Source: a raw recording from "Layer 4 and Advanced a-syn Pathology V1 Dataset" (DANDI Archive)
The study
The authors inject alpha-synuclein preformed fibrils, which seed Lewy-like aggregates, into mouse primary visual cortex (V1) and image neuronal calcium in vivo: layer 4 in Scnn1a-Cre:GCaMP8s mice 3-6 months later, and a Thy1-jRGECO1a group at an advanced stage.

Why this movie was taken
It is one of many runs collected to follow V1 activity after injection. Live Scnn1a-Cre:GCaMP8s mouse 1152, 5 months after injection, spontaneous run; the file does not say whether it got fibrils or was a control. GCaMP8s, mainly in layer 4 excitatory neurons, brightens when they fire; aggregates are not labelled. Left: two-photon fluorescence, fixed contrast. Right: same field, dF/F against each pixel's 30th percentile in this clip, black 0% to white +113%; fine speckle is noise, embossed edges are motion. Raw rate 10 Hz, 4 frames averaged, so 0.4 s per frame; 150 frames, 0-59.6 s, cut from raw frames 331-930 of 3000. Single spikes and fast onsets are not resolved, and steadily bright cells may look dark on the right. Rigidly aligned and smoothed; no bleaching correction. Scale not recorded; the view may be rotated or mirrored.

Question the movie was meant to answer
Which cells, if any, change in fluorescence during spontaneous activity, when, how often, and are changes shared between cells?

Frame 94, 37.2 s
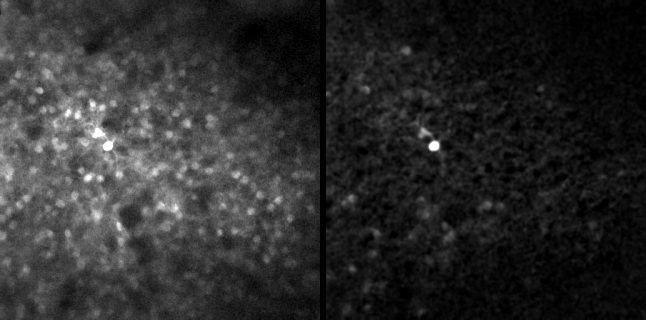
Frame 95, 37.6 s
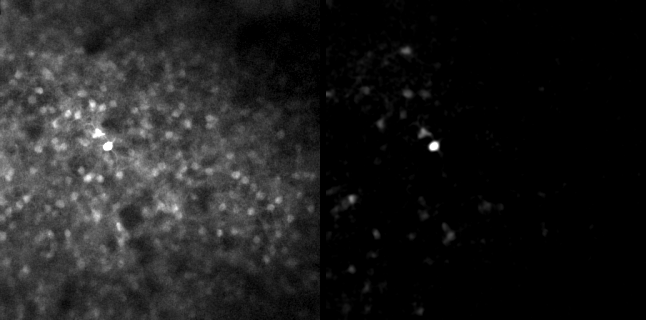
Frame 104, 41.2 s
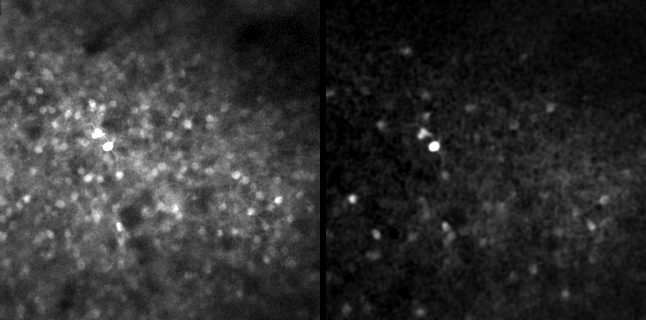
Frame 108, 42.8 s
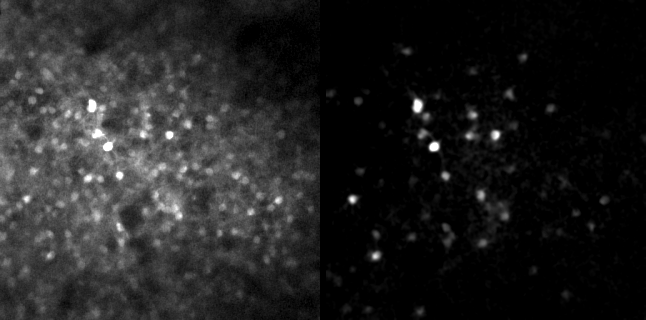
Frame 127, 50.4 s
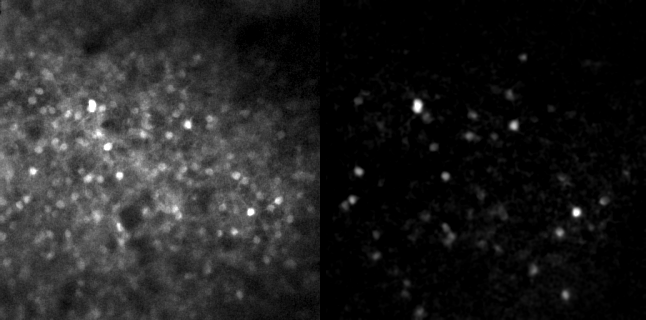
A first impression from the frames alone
Neighbouring cells peak in a slow succession around the intensely active neuron. Seen: the mid-field neuron starts at 35.6 s, the adjoining branched structure strengthens from 40.0 s, the soma above saturates at 42.4 s, and the soma below jumps at 44.4 s just before the first neuron drops. These close neighbours are recruited over about 9 s with the 42.4 s volley embedded in the sequence. Inference: seconds-long steps are too slow for direct synaptic conduction, so recurrent build-up, slow neuromodulation or a rise in extracellular potassium are possible; chance ordering of independent bouts is the main alternative.

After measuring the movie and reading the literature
Neighbour "relay" is part of field-wide change
Neighbouring brain cells did light up one after another, but 3 of 9 active near cells joined against 30 of 79 farther ones, so the sequence is better read as a sample of a change across the whole field than as a local relay.

The decisive tests of a relay, stimulating the mid cell and seeing its bout repeat, could not be run: it has one full bout here, and other runs of this mouse could not be matched.

The activity itself is real. The mid-field layer 4 neuron switches from near baseline to display saturation between 35.6 and 36.8 s; a soma above turns on at 41.6-42.4 s, and one below rises in steps.

Two members of the succession change on measurement. The branched structure brightens at 36.4-37.2 s, not 40 s. It is joined to the mid soma and follows it (r 0.76-0.87), so it is probably that neuron's dendrite, although its slight lag and second rise leave an overlapping cell possible. The soma below starts at 38.4-39.2 s, before the soma above, and steps again at 42.4 and 44.4 s, when cells across the field also rise. The stated order mixes onsets with clipped peaks.

The main problem is locality. From about 35 s the field changes its active population: early cells fade over about four seconds while others build to a volley at 42.4 s. Leaving out the branch, 3 of 9 active ROIs within 50 px join in the nine-second window, against 30 of 79 farther away (p=0.73). Distant onsets exceed circularly shifted traces (30 against 17.3); near onsets do not (3 against 2.6). Half of all windows that long contain three or more near onsets, so three neighbours turning on is ordinary. None of five other movies shows a significant near excess, one of them with a single seed bout.

Some measurements lean the other way. Among strong rises within 80 px, 7 of 11 near cells joined against 8 of 29 far ones (p=0.042, the lowest of 40 uncorrected tests). Near exceeded far in four of five other movies, with lowest p of 0.07 and 0.10. Power is limited: six added local recruits are detected in 82% of trials, two never, and planted distance order was missed. Broad local recruitment is therefore contradicted for this bout; an influence on one to three partners is not.

A focus shift is unlikely, but four-frame averaging, clipping and the one-minute excerpt limit timing and recurrence. The cause is untested. Image motion relates oppositely to the two groups, which would fit a change of behavioural state; V1 has excitatory cells with opposite running preferences, but there is no behaviour record. Spontaneous ensembles in mouse visual cortex are already described. No source paper was found and fibril status is unknown, so nothing here bears on pathology.

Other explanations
(a) Branch is the mid neuron's own dendrite: about 65%, compatible with the main explanation. For: link, shape, correlation. Against: lag of about 0.8 s, second rise at 40-41 s, bright baseline; an overlapping cell is possible.
(b) Behavioural-state change drives the switch: about 40%, inferred, compatible with the main explanation. Image motion correlates +0.62 with the early group and -0.56 with the late one, but with one clear transition, epoch-selected groups and no behaviour record.
(c) Chance order of independent bouts: about 10%. Against: far-field onset excess, though shared motion or baseline effects could inflate it.
(d) Local spread from the mid neuron (recurrent, potassium, neuromodulator): about 8%. For: strong-rise tendency, p=0.042 uncorrected; near above far in 4 of 5 other movies. Against: 3/9 vs 30/79, and no corrected significance.
(e) Focus or processing artefact: under 5%. Inactive-pixel pattern does change slightly at f91-92 (templates r 0.963 vs 0.983-0.989 within epochs), and inactive-cell changes there are slightly larger (sd 5.5%; 13% exceed 8%) than earlier (4.4%, 6%) but like the later pair (5.4%, 18%). Tile shifts are at most about 0.3 px. This cannot yield rises of 50-113% in selected somata over several frames. Averaging four raw frames hides order below 0.4 s; per-pixel 30th-percentile baseline and clipping distort peak sizes and times; the 60 s excerpt of 300 s limits recurrence. A single plane cannot tell dendrite from overlapping cell.
(f) Fibril pathology: untestable, injection status unknown.

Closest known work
PMC8376248 (nearest; opened, passages): spontaneous co-active ensembles in awake mouse visual cortex, tested against circular shifts. Same: groups of V1 cells co-active without a stimulus. Differs: layer 2/3, 5-minute sessions, no relay from one cell in the passages read. Left over here: only a single layer 4 example of an ensemble change, with nothing established as new.
PMC5030095 (opened, passages): V1 layers 2/3 and 4; in darkness 28% of layer 2/3 excitatory cells were locomotion-responsive and 10% inhibited by running; layer 4 not significantly different. Same: opposite state preferences. Differs: running measured; no fibrils.
PMC8643497 (opened, passages): striatal fibril seeding raises spontaneous activity and whisking-related correlation in S1 layer 2/3, without change in stationary correlations. Same: fibrils and in vivo imaging. Differs: area, layer, route; no neighbour sequence in passages read.
PMC11888233 (search opening only): locomotion and rest modules in mouse V1.

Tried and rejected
Focus jump at 36 s: a small pattern change exists but inactive cells and tile shifts do not support a jump large enough.
Travelling front along the mid-to-below process: none seen at 0.4 s per frame; the process correlates with the mid soma (0.70 near it, 0.54 farther). Which cell owns it is not established.
Order by distance: rho 0.04 field-wide, 0.12 within 80 px, but planted order was not detected reliably, so this test is weak.
First positive control planted onsets in all 18 near ROIs, an unrealistically strong case; replaced by graded injections.
Matching the other runs of mouse 1152 by translation failed.

